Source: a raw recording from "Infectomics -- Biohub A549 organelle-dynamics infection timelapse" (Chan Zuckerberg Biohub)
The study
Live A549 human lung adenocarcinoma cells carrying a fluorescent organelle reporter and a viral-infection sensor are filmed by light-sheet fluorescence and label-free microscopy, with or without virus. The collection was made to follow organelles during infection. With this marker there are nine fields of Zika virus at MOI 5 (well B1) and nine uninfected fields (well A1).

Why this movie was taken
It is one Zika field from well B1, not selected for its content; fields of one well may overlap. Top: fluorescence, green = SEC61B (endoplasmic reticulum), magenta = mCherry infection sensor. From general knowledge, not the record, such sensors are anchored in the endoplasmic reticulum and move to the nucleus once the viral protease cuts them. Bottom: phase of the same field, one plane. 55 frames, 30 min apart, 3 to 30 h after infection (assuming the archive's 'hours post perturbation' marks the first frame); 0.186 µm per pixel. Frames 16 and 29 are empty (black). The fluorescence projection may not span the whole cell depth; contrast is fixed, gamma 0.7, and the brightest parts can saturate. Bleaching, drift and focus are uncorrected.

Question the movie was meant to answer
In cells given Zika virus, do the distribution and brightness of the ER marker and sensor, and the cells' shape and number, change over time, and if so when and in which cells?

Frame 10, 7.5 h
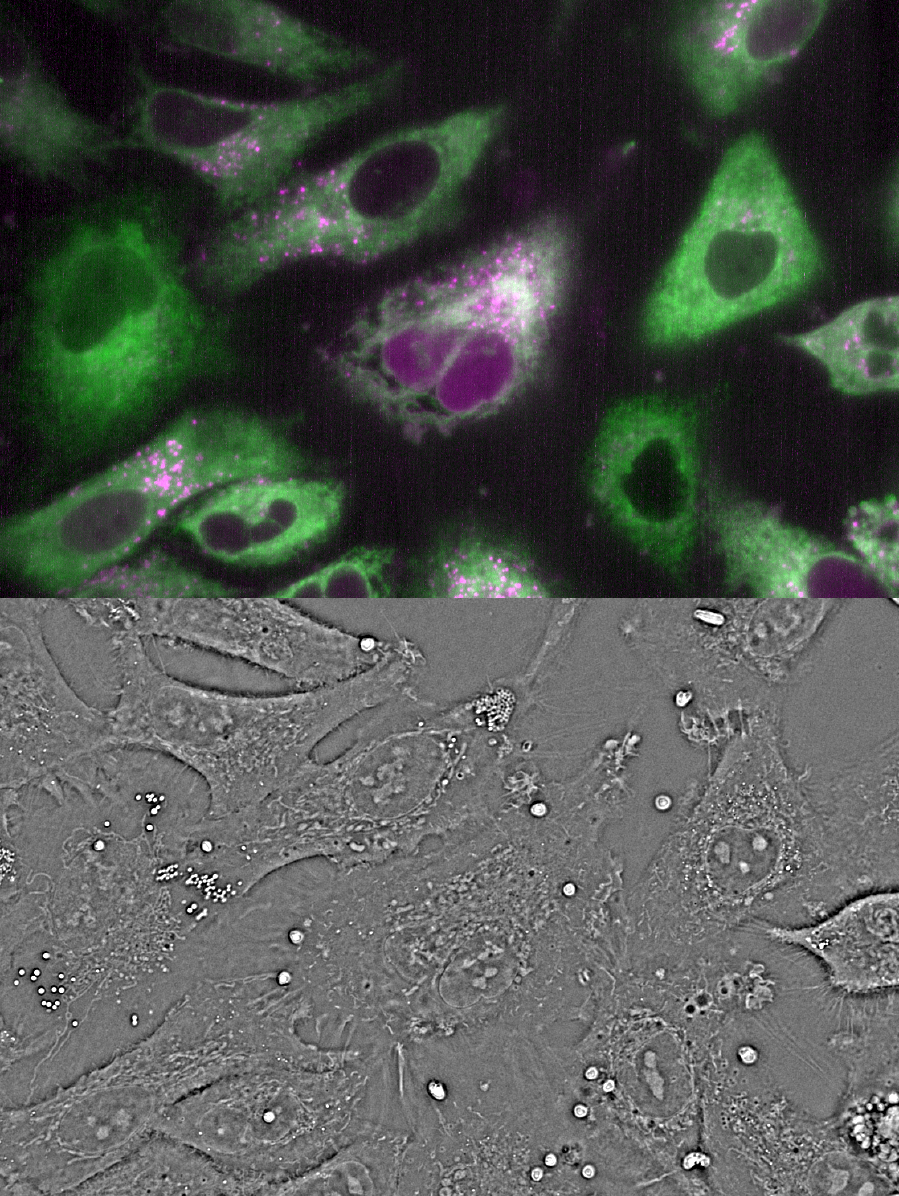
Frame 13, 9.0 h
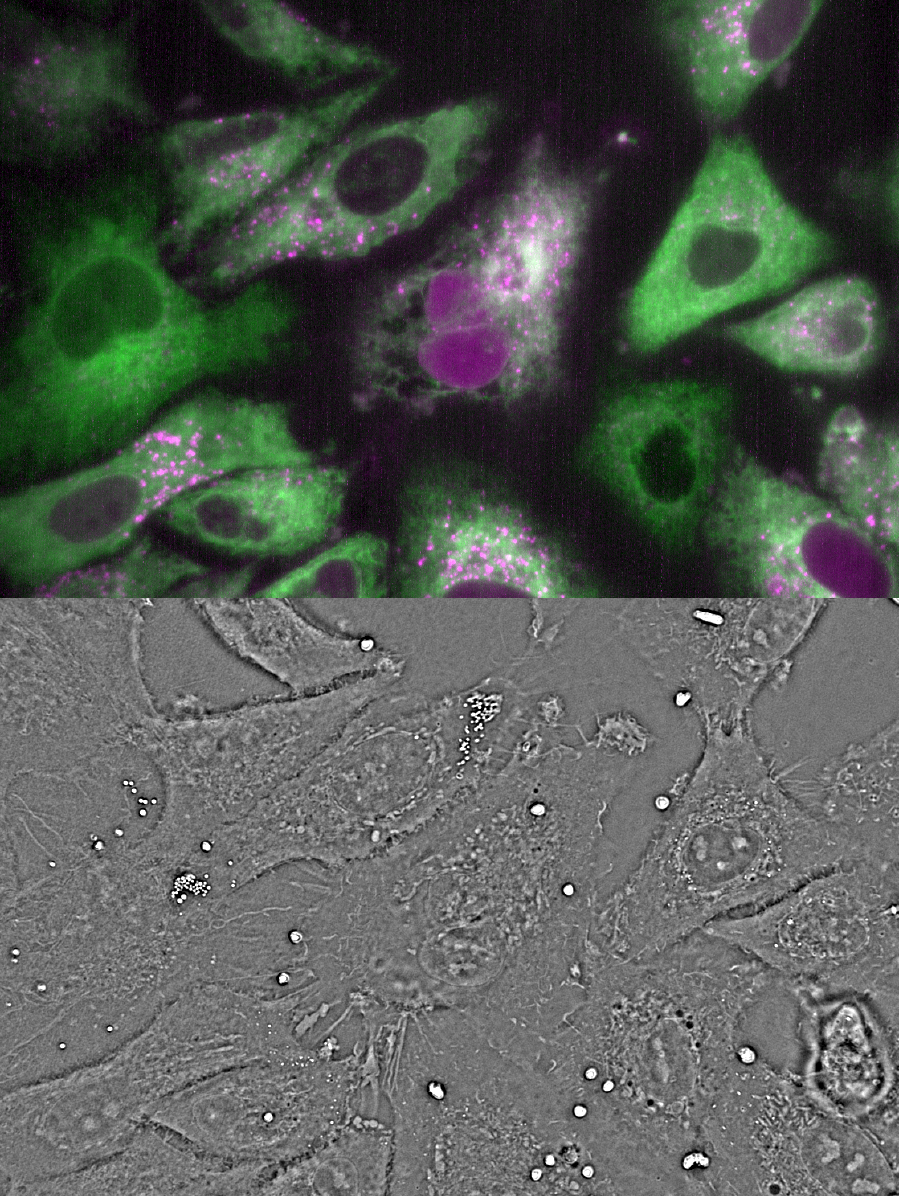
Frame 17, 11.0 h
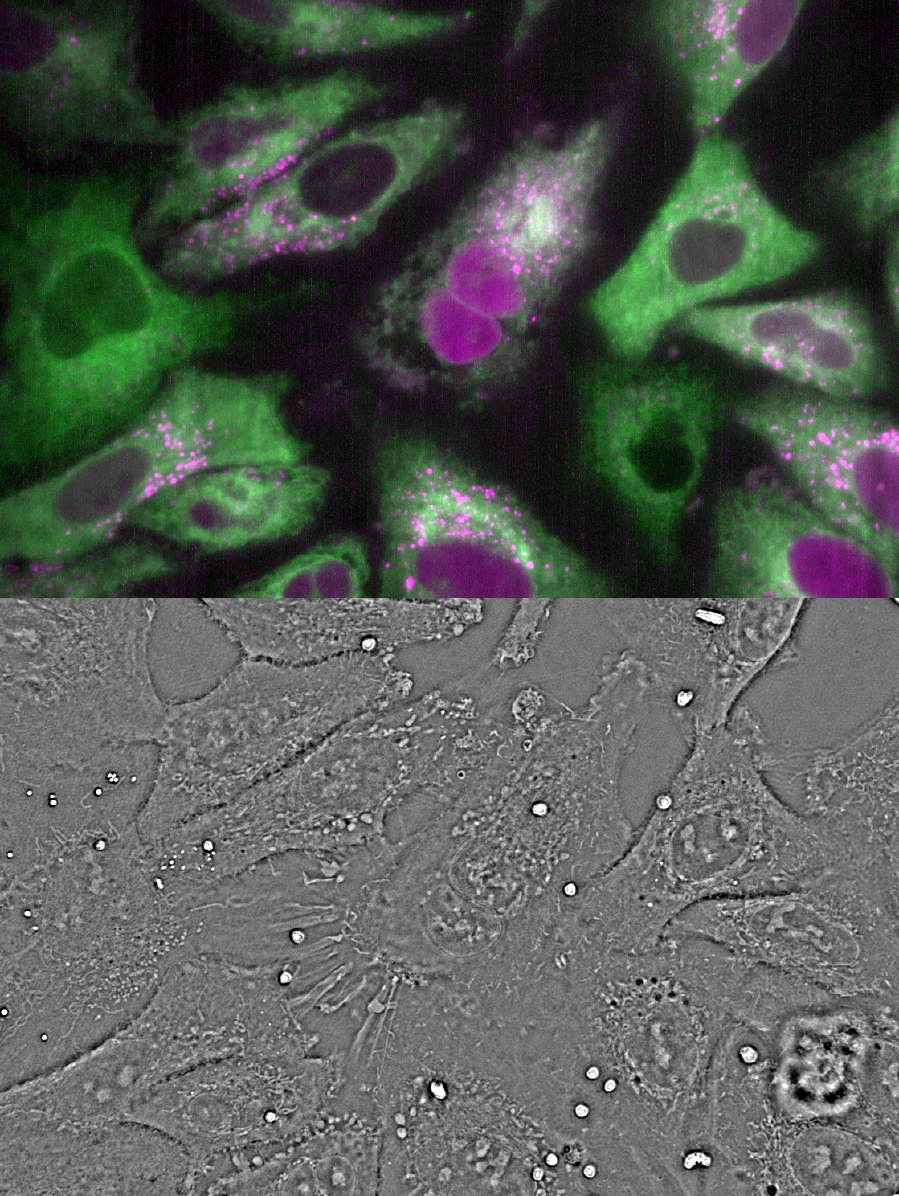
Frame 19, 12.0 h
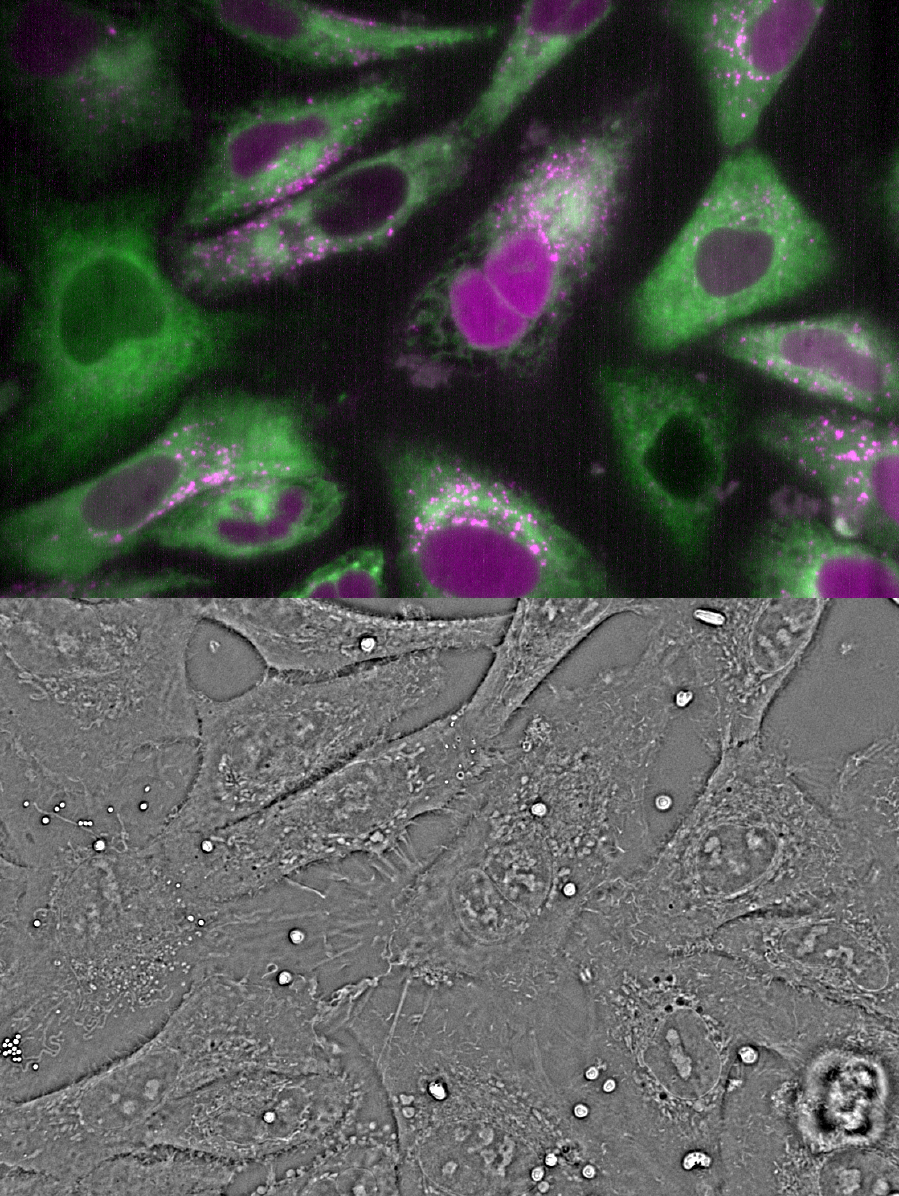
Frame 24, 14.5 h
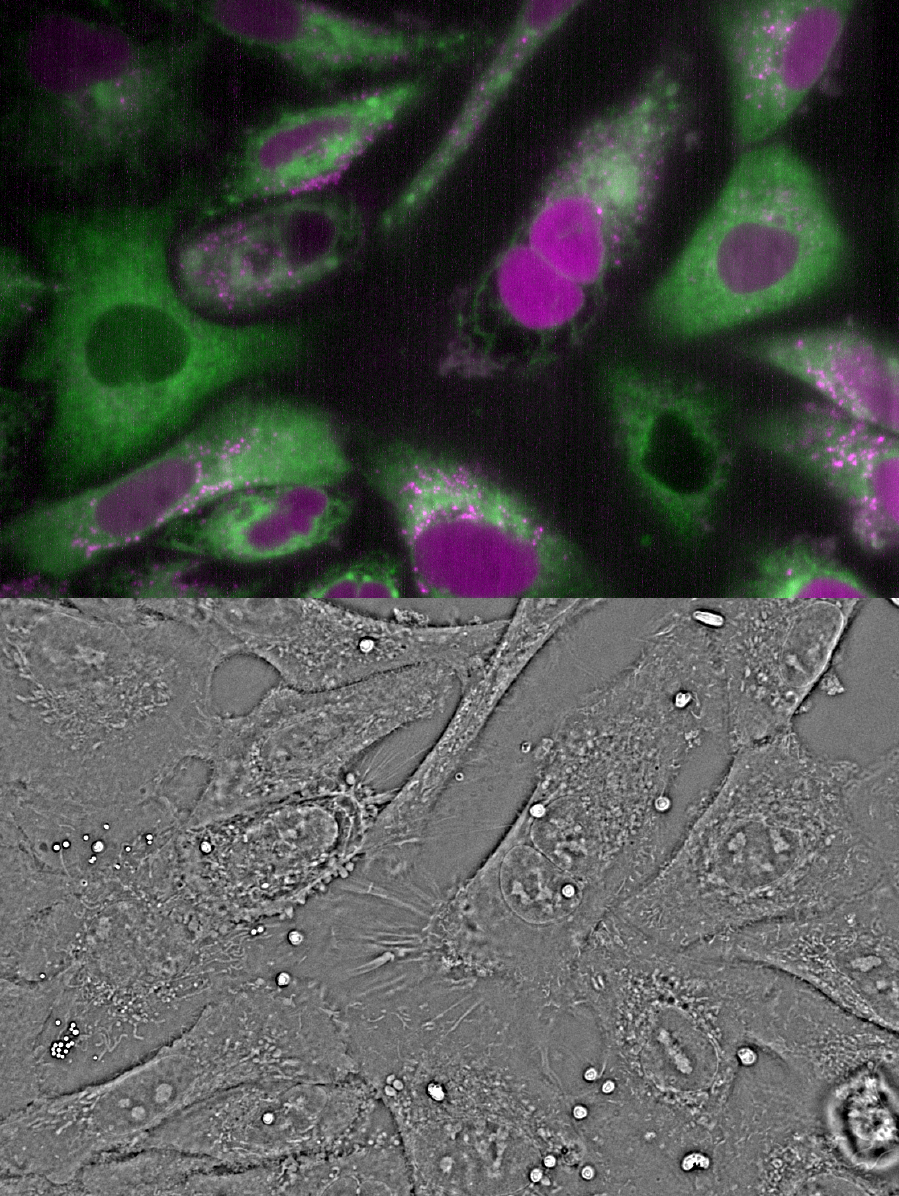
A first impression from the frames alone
Compact juxtanuclear ER masses form only in sensor-positive cells, and the first grows from a focus already present at 7.5 h. Seen: in the binucleate cell SEC61B is already concentrated beside the nuclei at 7.5-9.5 h. The same place holds a rounded, sharply bounded mass by 16-18 h, and it persists. Three other sensor-positive cells gain similar masses later, and in the upper-left cell the mass indents the nucleus into a kidney shape. Earlier notes report none in two uninfected fields. Known: Zika gathers ER near the nucleus into replication compartments. Inference: the mass matures at a pre-existing ER/centrosomal hub, with sensor release (rising from about 6 h) preceding compaction by roughly ten hours. That order, followed in one living cell, is the useful part. Organized smooth ER caused by the tagged reporter is the main alternative.

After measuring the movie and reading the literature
Zika gathers ER into balls beside nuclei
In some cells given Zika virus (3 of 12 counted here), the endoplasmic reticulum gathers into a dense ball beside the nucleus; in the one cell followed from start to finish, the ball lies where this membrane was already concentrated hours earlier.

The decisive tests cannot be run here: there is no viral-protein or centrosome stain, no z-stack, and one well per condition. Identity and mechanism below are inferred; shapes and times are seen.

Zika builds its replication sites from the endoplasmic reticulum, so a dense ER ball beside the nucleus is expected. At 20.5 h, 3 of 12 classifiable cells in this field have one; a fourth, bottom-centre, is only lumpy. A second Zika field has 5 of 14 at 27.5 h, a third about 2 of 9, poorly formed. Three uninfected fields have 0 of about 36 (by eye, unblinded). An automated score agrees in direction.

Projection of a thick region could mimic a mass. Thickness alone should raise both channels alike. In nine of nine late masses from the two clearer Zika fields, SEC61B is enriched more than the red channel; in six control regions both rise about equally. This argues against a pure thickness artefact, though sensor cleavage confounds the red channel, and one region in the third field goes the other way.

The claim that masses form only in sensor-positive cells fails. The main field gives 3 of 9 against 0 of 3, too few to show dependence, and in B1_002001 a cell with no detectable nuclear sensor gains a dense juxtanuclear region, most simply an infected cell lacking the sensor. Most sensor-positive cells have no sharp mass.

In the binucleate cell a focus seen from about 7.5 h, ring-like at 8-10 h, lies where a ball of about 116-132 µm² sits by 17.5-20.5 h. But its contrast is unchanged from 7.5 h, so it enlarges and rounds rather than condenses. Nuclear sensor rises together with the early focus and precedes only the rounded form, by six to nine hours; in the lower-left cell the gap is small. At 7.5 h the focus enriches both channels alike, like ordinary control ER, and perinuclear concentration was present at 3 h. The focus may simply be normal ER at the site where the compartment later forms. Nuclear lobing preceded both indenting masses.

The late masses are most probably the known Zika viroplasm. The nearest paper, PMC8699624, describes a compact juxtanuclear ER toroid around the centrosome with a bean-shaped nucleus, in 23% of cells at 12 h and 79% at 24 h. PMC10754076 followed live ER clusters merging from 16 h, and PMC9640912 paired a release sensor with live ER in dengue. What is left is one cell followed earlier with both readouts. The dataset has no paper.

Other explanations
1. Early focus = ordinary perinuclear/centrosomal ER in a retracting, thicker cell: about 60%. For: both channels rise together at 7.5 h, as in controls; concentration present from 3 h. Against: persists at one site and becomes the mass site; green/red ratio of enrichment goes 1.1 at 7.5 h to 1.3-1.5 at 11-20.5 h, though sensor cleavage alone could do that. 
2. Late mass = thickness in projection only: about 5%. Against: red rises less than green in the same pixels, sharp edge. The red channel is an imperfect control because the sensor is being cleaved. 
3. Generic ER stress or pre-death collapse: about 10%. For: many Zika cells die. Against: masses persist for hours in spread cells. 
4. Organized smooth ER from the SEC61B reporter: about 5%; not seen in about 36 uninfected cells, including bright ones. 
5. Well difference other than virus: cannot be excluded with one well each. 
6. Sensor-negative cell with a mass: probably infected but not expressing the sensor (inferred).

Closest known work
NEAREST: PMC8699624 (opened, passages): Zika condenses ER of SNB19 cells into one compact juxtanuclear viroplasm, 23% of cells at 12 h and 79% at 24 h; mostly toroidal, associated with centrosome and Golgi; nucleus typically bean-shaped. Same: mass, location, timing, ring form, concave nucleus. Differs: passages read do not follow assembly in one cell or use a protease sensor. 
PMC10754076 (opened, passages): live SIM of ER in Zika-infected HeLa; clusters grow and merge into perinuclear main compartments at 16-28 h; over 80% of infected cells at 32 h. Differs: starts at 16 h, no protease sensor in passages read. 
PMC9640912 (opened, passages): live ER plus nuclear-release sensor in dengue-infected U2OS; release from about 8 h, half-maximum about 14 h, correlates with perinuclear ER intensity. Differs: dengue, intensity rather than a discrete mass. 
PMC13517270 (opened, passages): NS3 alone makes a similar, mostly spherical structure; virus-made ones toroidal 96%. 
PMC12336820 (opened, passages): sensor cleavage kinetics; no ER mass timing found. 
PMC7708840 (not opened; abstract): dense central ER matrix in Zika infection. 
Left as new: one A549 cell followed from 3 h with both readouts, descriptive only.

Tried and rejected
Blob detector: low-threshold hits include nuclear rims, dying and thick cells, and it under-scores the large late binucleate mass (1.13-1.33 at 17.5-20.5 h, no hit at 21.5 h), so its counts are not cell counts. Rising density as a measure of compaction: flat from 7 h. Red channel as a thickness control: useful but confounded by sensor cleavage. Surround ratios depend on hand-placed regions; before 14 h in the lower-left cell they overlap nucleus or normal ER. Frame 9 sensor value rejected (striping). Phase gives no clear boundary for the early focus. Search on Sec61-induced organized ER found nothing relevant. No search hit timed sensor release against compartment rounding in one cell. Not runnable here: viral or centrosomal staining, z-stacks, independent wells.

